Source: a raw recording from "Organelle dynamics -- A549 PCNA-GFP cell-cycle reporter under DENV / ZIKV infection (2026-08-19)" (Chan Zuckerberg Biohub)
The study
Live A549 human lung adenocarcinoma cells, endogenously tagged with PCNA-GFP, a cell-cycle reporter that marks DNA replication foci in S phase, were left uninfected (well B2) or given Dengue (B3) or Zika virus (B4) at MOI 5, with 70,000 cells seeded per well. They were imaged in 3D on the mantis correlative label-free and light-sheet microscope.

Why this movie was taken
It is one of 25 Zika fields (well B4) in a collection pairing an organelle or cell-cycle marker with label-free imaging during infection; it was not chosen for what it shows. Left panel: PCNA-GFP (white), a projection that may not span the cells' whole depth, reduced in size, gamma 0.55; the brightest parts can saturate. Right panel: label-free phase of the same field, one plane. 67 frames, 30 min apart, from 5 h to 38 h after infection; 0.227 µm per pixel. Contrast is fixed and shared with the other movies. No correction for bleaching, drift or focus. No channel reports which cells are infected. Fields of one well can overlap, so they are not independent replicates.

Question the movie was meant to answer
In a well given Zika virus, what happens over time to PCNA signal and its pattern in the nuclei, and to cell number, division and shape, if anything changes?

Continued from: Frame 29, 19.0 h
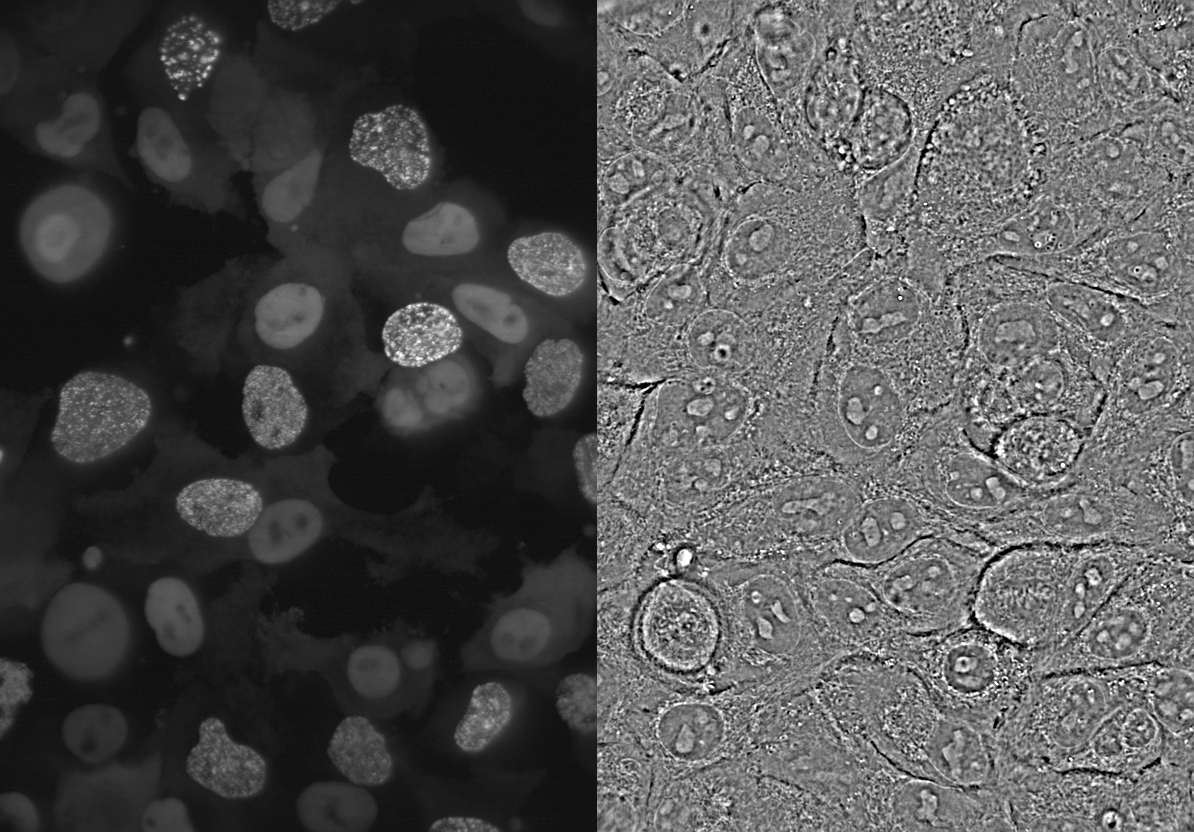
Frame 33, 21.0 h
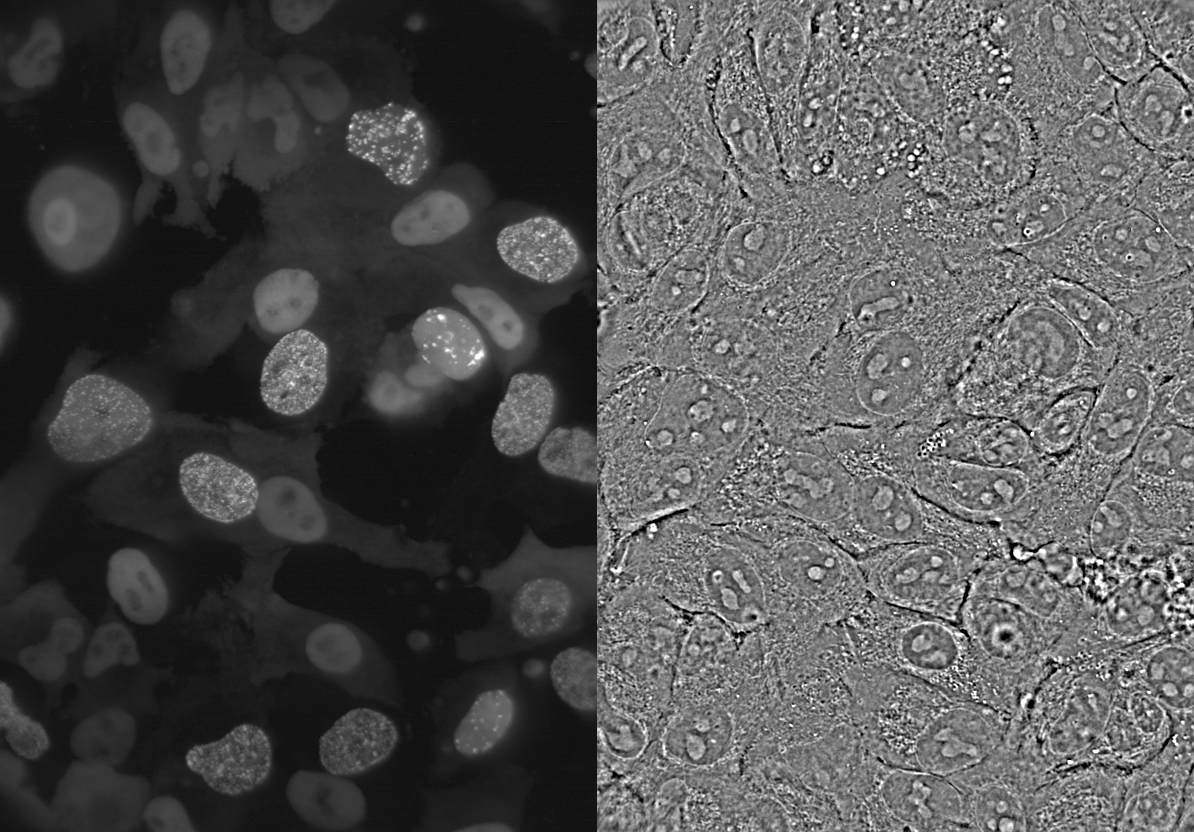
Replication is finishing in several cells, and the last step is abrupt. The central compact nucleus gathers its PCNA into large, bright clusters by 20.5 h. By 21.0 h it keeps only a few spots in a raised diffuse pool, as clamps are unloaded when late domains finish. The lower-right nucleus follows the same course, and the upper-edge nucleus goes from focal to smooth by 19.5 h, consistent with G2. A smooth right-hand nucleus gains foci by 21.0 h, so S entry also continues.

The lower-left metaphase cell becomes two daughters by 19.5 h; both have dim nuclear PCNA by 21.0 h, faster recovery than in the earlier sister pairs. A rounded cell without clear PCNA-GFP also divides and spreads.

The long-rounded cell on the left is unchanged, its PCNA-rich nucleus sharply bounded as in interphase. Bubbly material on the right looks like dead-cell debris, with no identifiable source or link to Zika.

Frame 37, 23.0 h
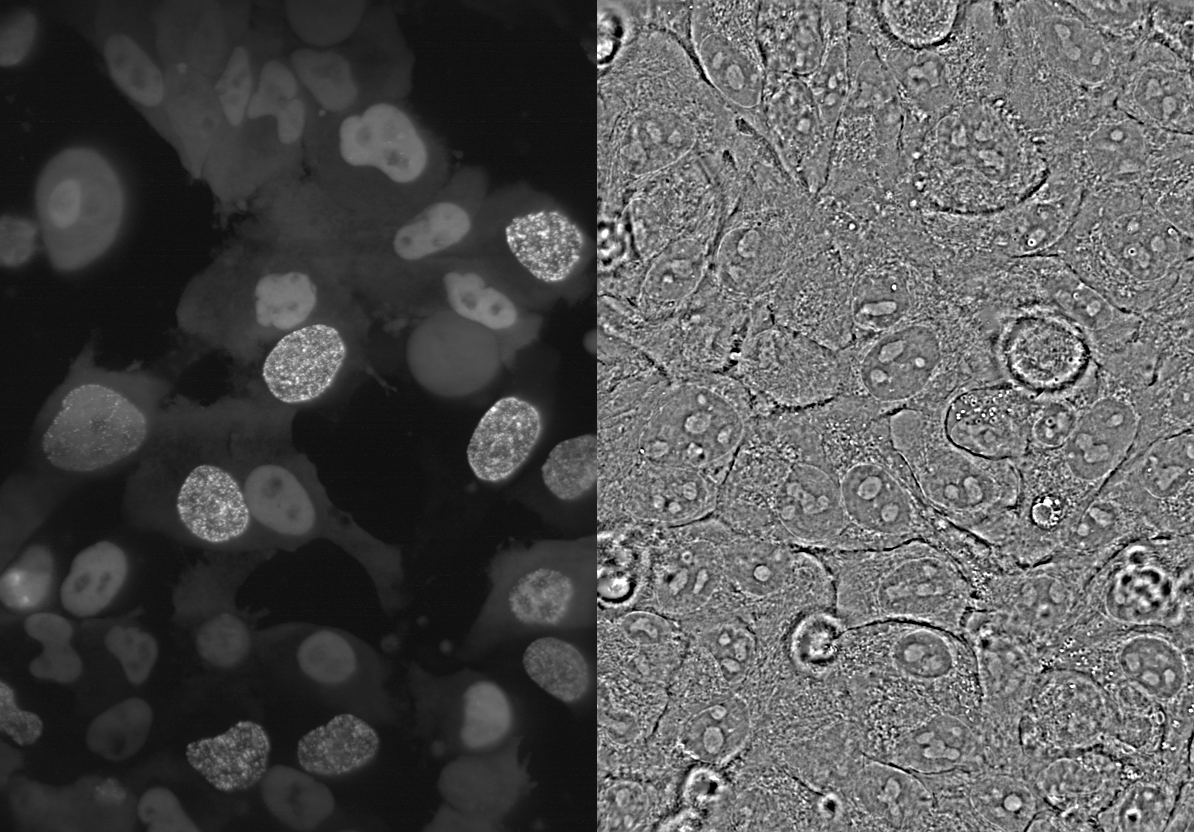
Cells are still passing from S through a short G2 into mitosis. The central nucleus loses its last foci by 21.5 h, stays smooth, becomes indented at 22.5 h and disperses its PCNA through a round cell by 23.0 h, so its G2 lasted about 1.5 h. The smooth lobes beside it vanish at the same step, so they may be part of this cell, such as thick cytoplasm, although overlap is not excluded. At the upper edge, one smooth cell probably enters mitosis at 21.5 h and another by 23.0 h, and a lower-edge cell rounds with dispersed PCNA at 22.0 h. The nearby focal nucleus clears its late-S foci by 22.5 h, consistent with G2.

Two smooth central nuclei develop deeper folds. In other work Zika replication membranes gather on one side of the nucleus in A549 cells (PMC13288479) and might press on it, but crowding or tension could also do this, and infection is unmarked.

More bubbly, rounded bodies lie over the layer, suggesting death or drifting debris. The round cell on the left still holds its bounded nucleus.

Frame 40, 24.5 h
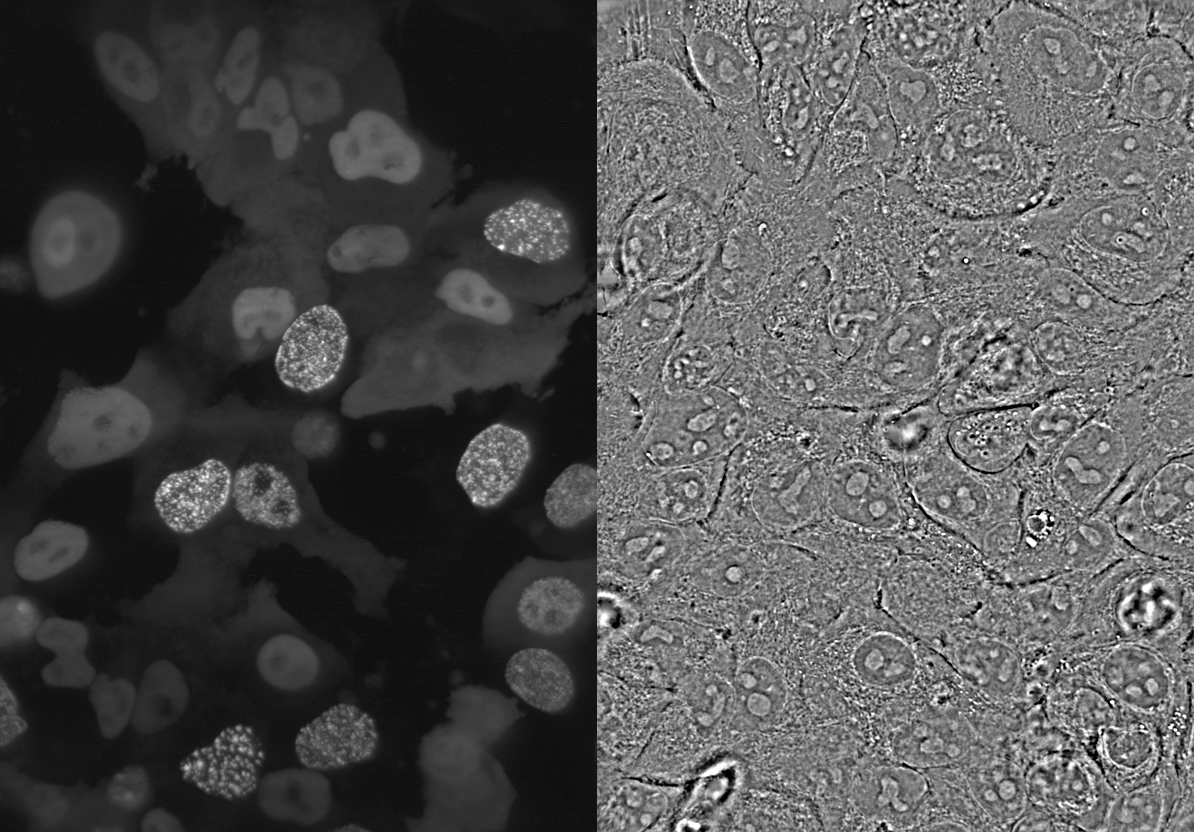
Cells are still dividing and entering S 24.5 h after infection. The central cell, round with dispersed PCNA at 23.0 h, is split and blebbing by 23.5 h; its daughters have flattened by 24.0 h, and only faint nuclear PCNA is visible at 24.5 h, so the nuclear pool again recovers slowly. At lower right, a smooth nucleus disperses its PCNA into a round cell by 23.5 h, then respreads as an irregular mass, probably two daughters.

The smooth right nucleus of the lower-middle pair shows only sparse spots at 23.5 h, but is full of foci by 24.0 h as its diffuse pool falls, marking S entry. Meanwhile the irregular nucleus near the lower edge gathers fine foci into large clusters, as in late replication, and the large left nucleus loses its last spots by 24.5 h, consistent with G2.

The deeply notched nucleus remains smooth; its cause is unresolved. A dim granular body changes place between frames, supporting drifting debris. No Zika-specific block is evident.

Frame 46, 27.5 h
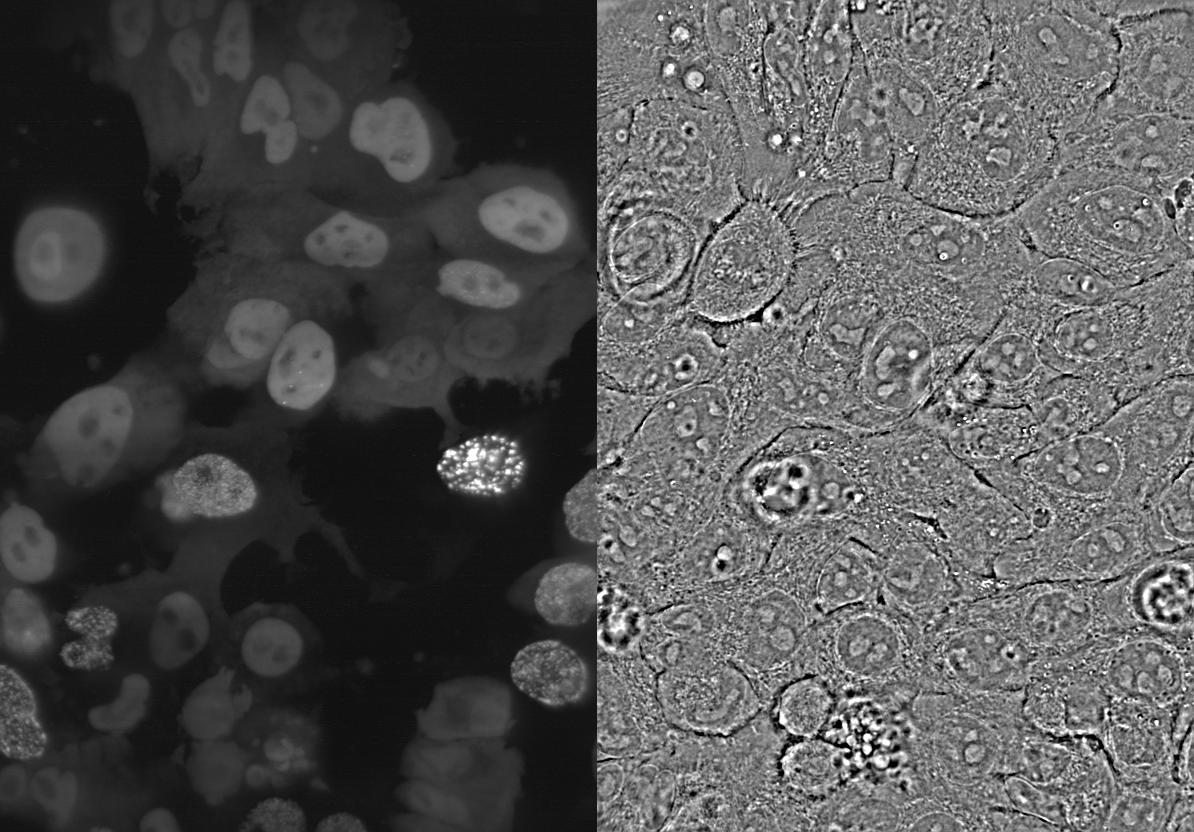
Two cells die abruptly during S phase, the first deaths seen in replicating nuclei here. The left cell of the lower-middle pair has a nucleus full of PCNA foci at 24.5 h; by 25.0 h PCNA remains only in small round bodies, and phase shows a bubbling mass there. A lower cell with coarsening foci collapses the same way between 26.5 and 27.0 h. Nuclear breakup with blebbing suggests apoptosis. In other work A549 cells resist Zika-induced apoptosis unless RIG-I sensing is lost (PMC7349056), and infection is unmarked here, so replication stress or spontaneous death could also do this.

Death is selective: the first cell's neighbour keeps replicating, and beside the second, a nucleus that cleared its late-S foci by 25.5 h rounds by 27.0 h and becomes two daughters by 27.5 h. The upper-right and central nuclei cluster, then shed their foci, reaching probable G2 by 27.0 and 27.5 h. A lobed left nucleus gains foci from 27.0 h, so a misshapen nucleus can still enter S. The central daughters regain nuclear PCNA about 4 h after division.

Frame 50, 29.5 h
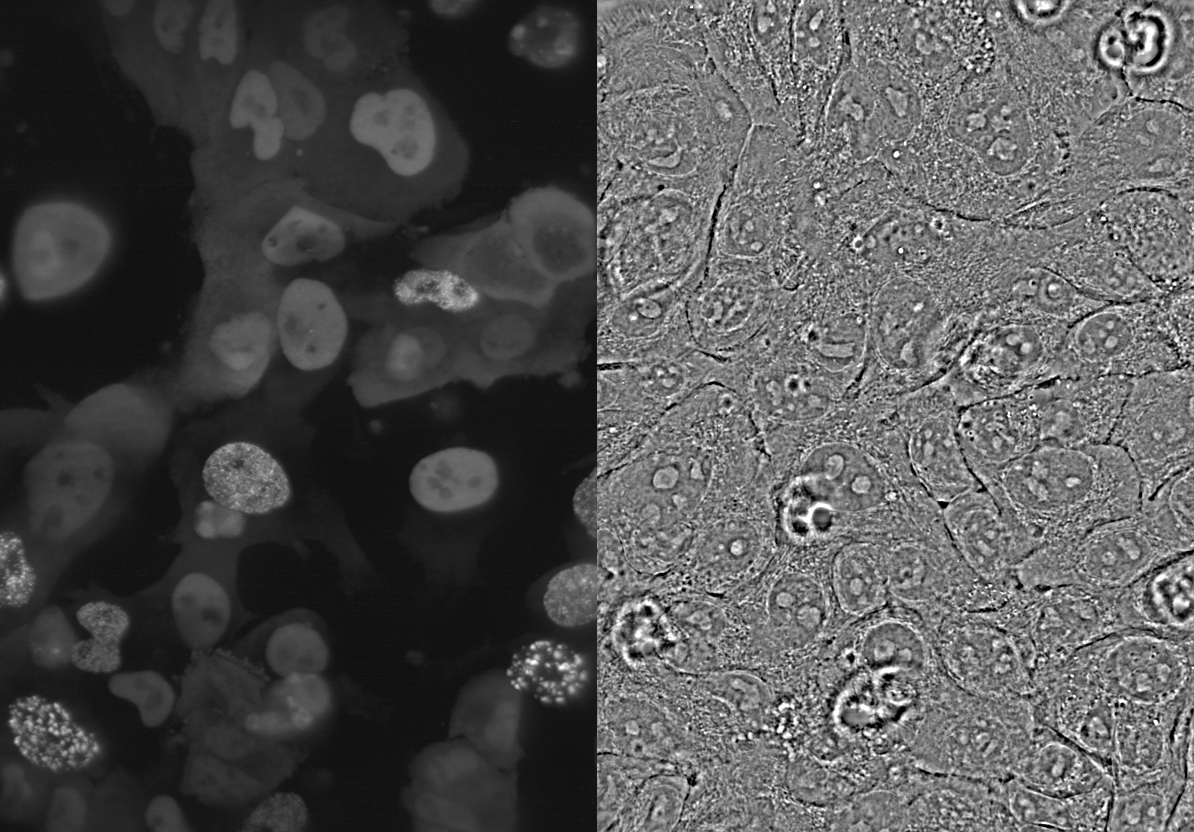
Cells still carry replication through to division at 29.5 h. The upper-right nucleus, smooth since 27.0 h, rounds with a metaphase plate at 28.5 h and is two daughters by 29.0 h. By 29.5 h one spreading daughter has a nucleus dimmer than its cytoplasm, so PCNA has not yet been re-imported after the envelope reformed. At upper left, a rounded cell without clear PCNA-GFP also divides.

The right-hand late-S nucleus drops from many bright clusters to a few spots by 28.0 h and is smooth by 28.5 h, unloading its last clamps into G2. Meanwhile the nucleus below the dividing cell enters S at 28.0 h, then bends while replicating, possibly squeezed by the spreading daughters. Two other nuclei coarsen their foci toward late S.

PCNA-containing dead-cell bodies persist, including one beside a nucleus that keeps replicating. The long-rounded cell on the left stays compact around its bounded nucleus and does not divide. No Zika-specific block is evident.

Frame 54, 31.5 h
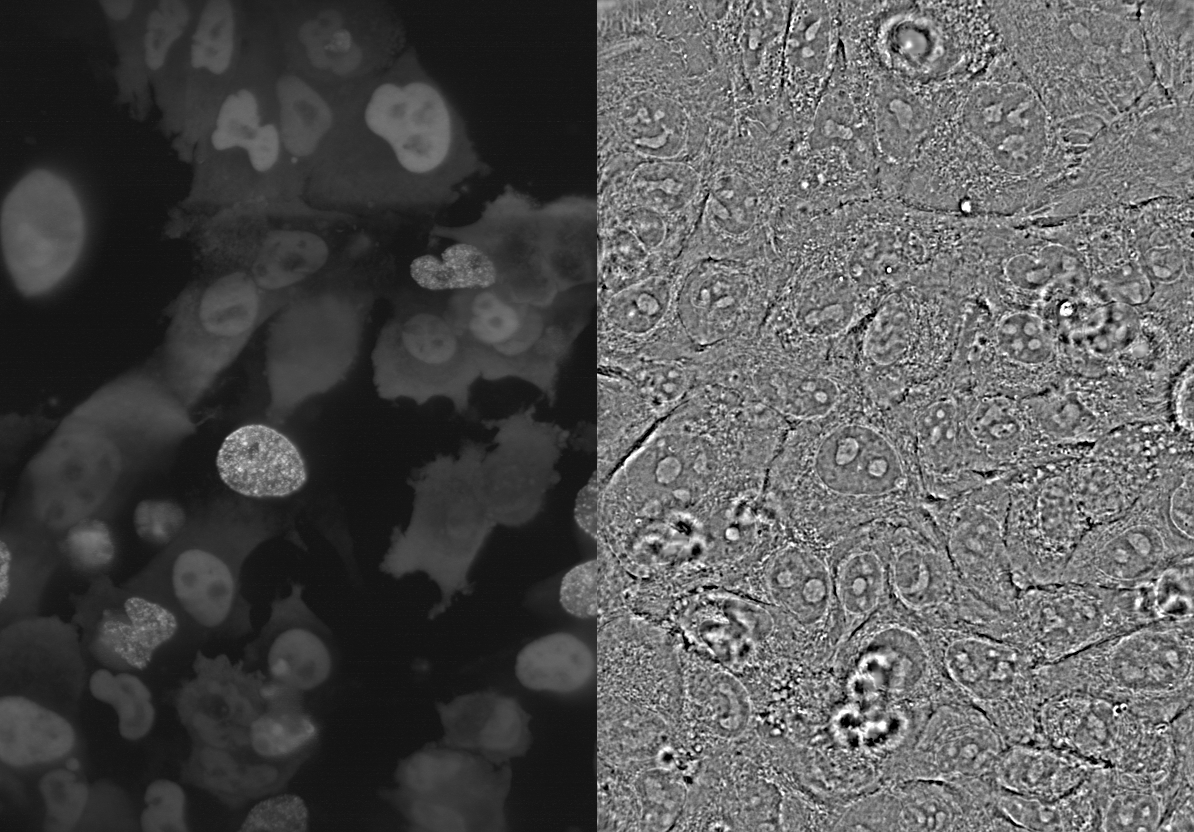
Replication still hands over to G2 and division at 31.5 h. Two late-S nuclei, one at lower left and one at right, carry large PCNA clusters at 29.5 h and keep only a few faint spots at 30.0 h, so most of their last clamps are unloaded within one frame interval. The right-hand nucleus that turned smooth at 28.5 h rounds by 30.5 h with PCNA excluded from a metaphase plate, divides by 31.0 h and spreads, giving a G2 of about 2 h.

The central G2 nucleus releases its PCNA through the cell by 30.0 h, then the cell blebs strongly. By 31.5 h it has respread with smooth edges and no concentrated nuclear PCNA. Respreading argues for mitotic exit over death, but neither a plate nor a furrow is seen, and phase shows only one nucleus, so the cell may have left mitosis without dividing.

The bent upper-right nucleus keeps replicating with finer foci. The round cell on the left is still compact and increasingly blurred. Dead-cell bodies shift over living neighbours; none shows a link to Zika.

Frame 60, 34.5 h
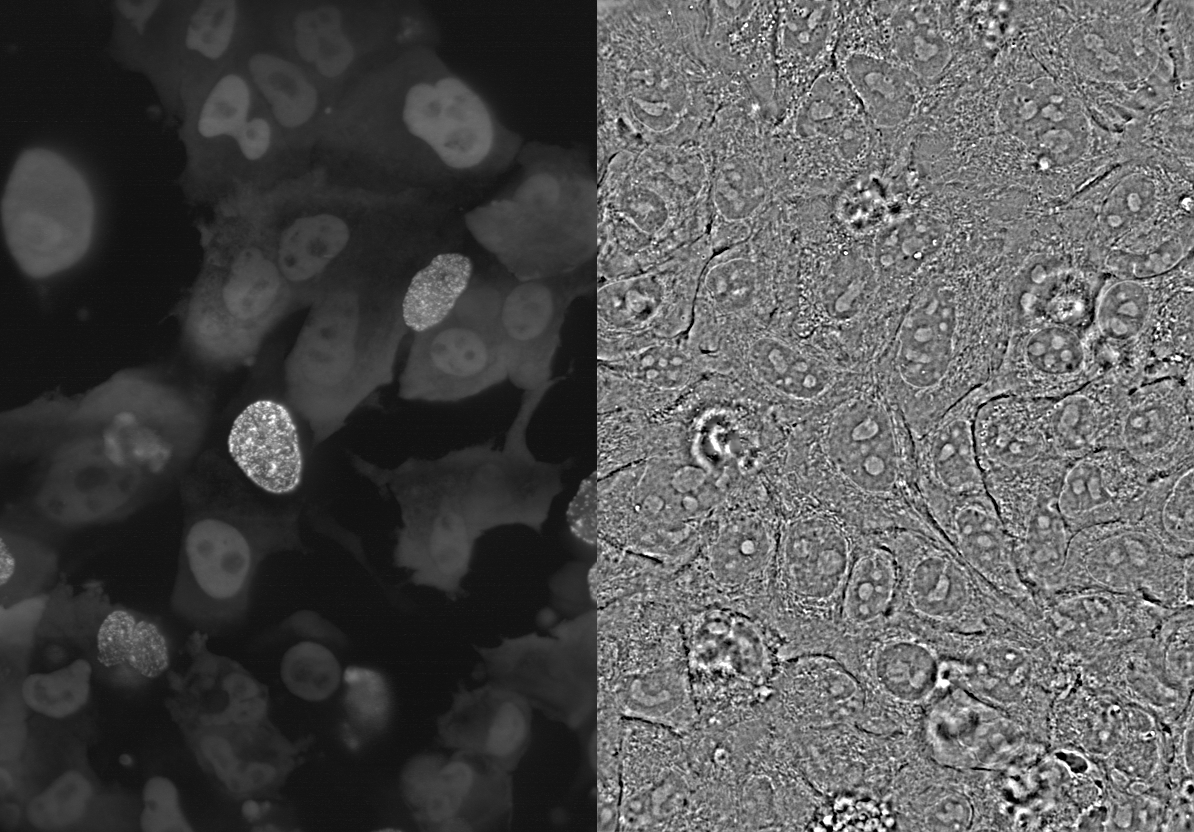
The two nuclei that finished replication at about 30.0 h, at lower left and right, have gone on to mitosis: both cells are round with dispersed PCNA at 32.0 h, so their G2 lasted about 2 h. They are no longer round by 32.5 h and later spread, consistent with division, though both lie near the edge and their daughters are not clearly seen.

S phase advances more slowly. The central nucleus exchanges fine foci for coarser, brighter ones, consistent with progress toward later-replicating domains. The upper-right nucleus unbends into an oval while replicating, so its deformation was reversible, as expected from transient squeezing. The notched lower-left nucleus also keeps its foci.

The cell that blebbed after mitosis survives: faint PCNA marks its nucleus from about 32.5 h. Phase shows one elongated nucleus about as large as the parent's and no sister beside it. Exit from mitosis without division, leaving a doubled genome, fits best, though DNA content is not measured.

Dead-cell bodies shift and fragment over intact neighbours, while the left-hand round cell remains round. No Zika-specific block is evident.

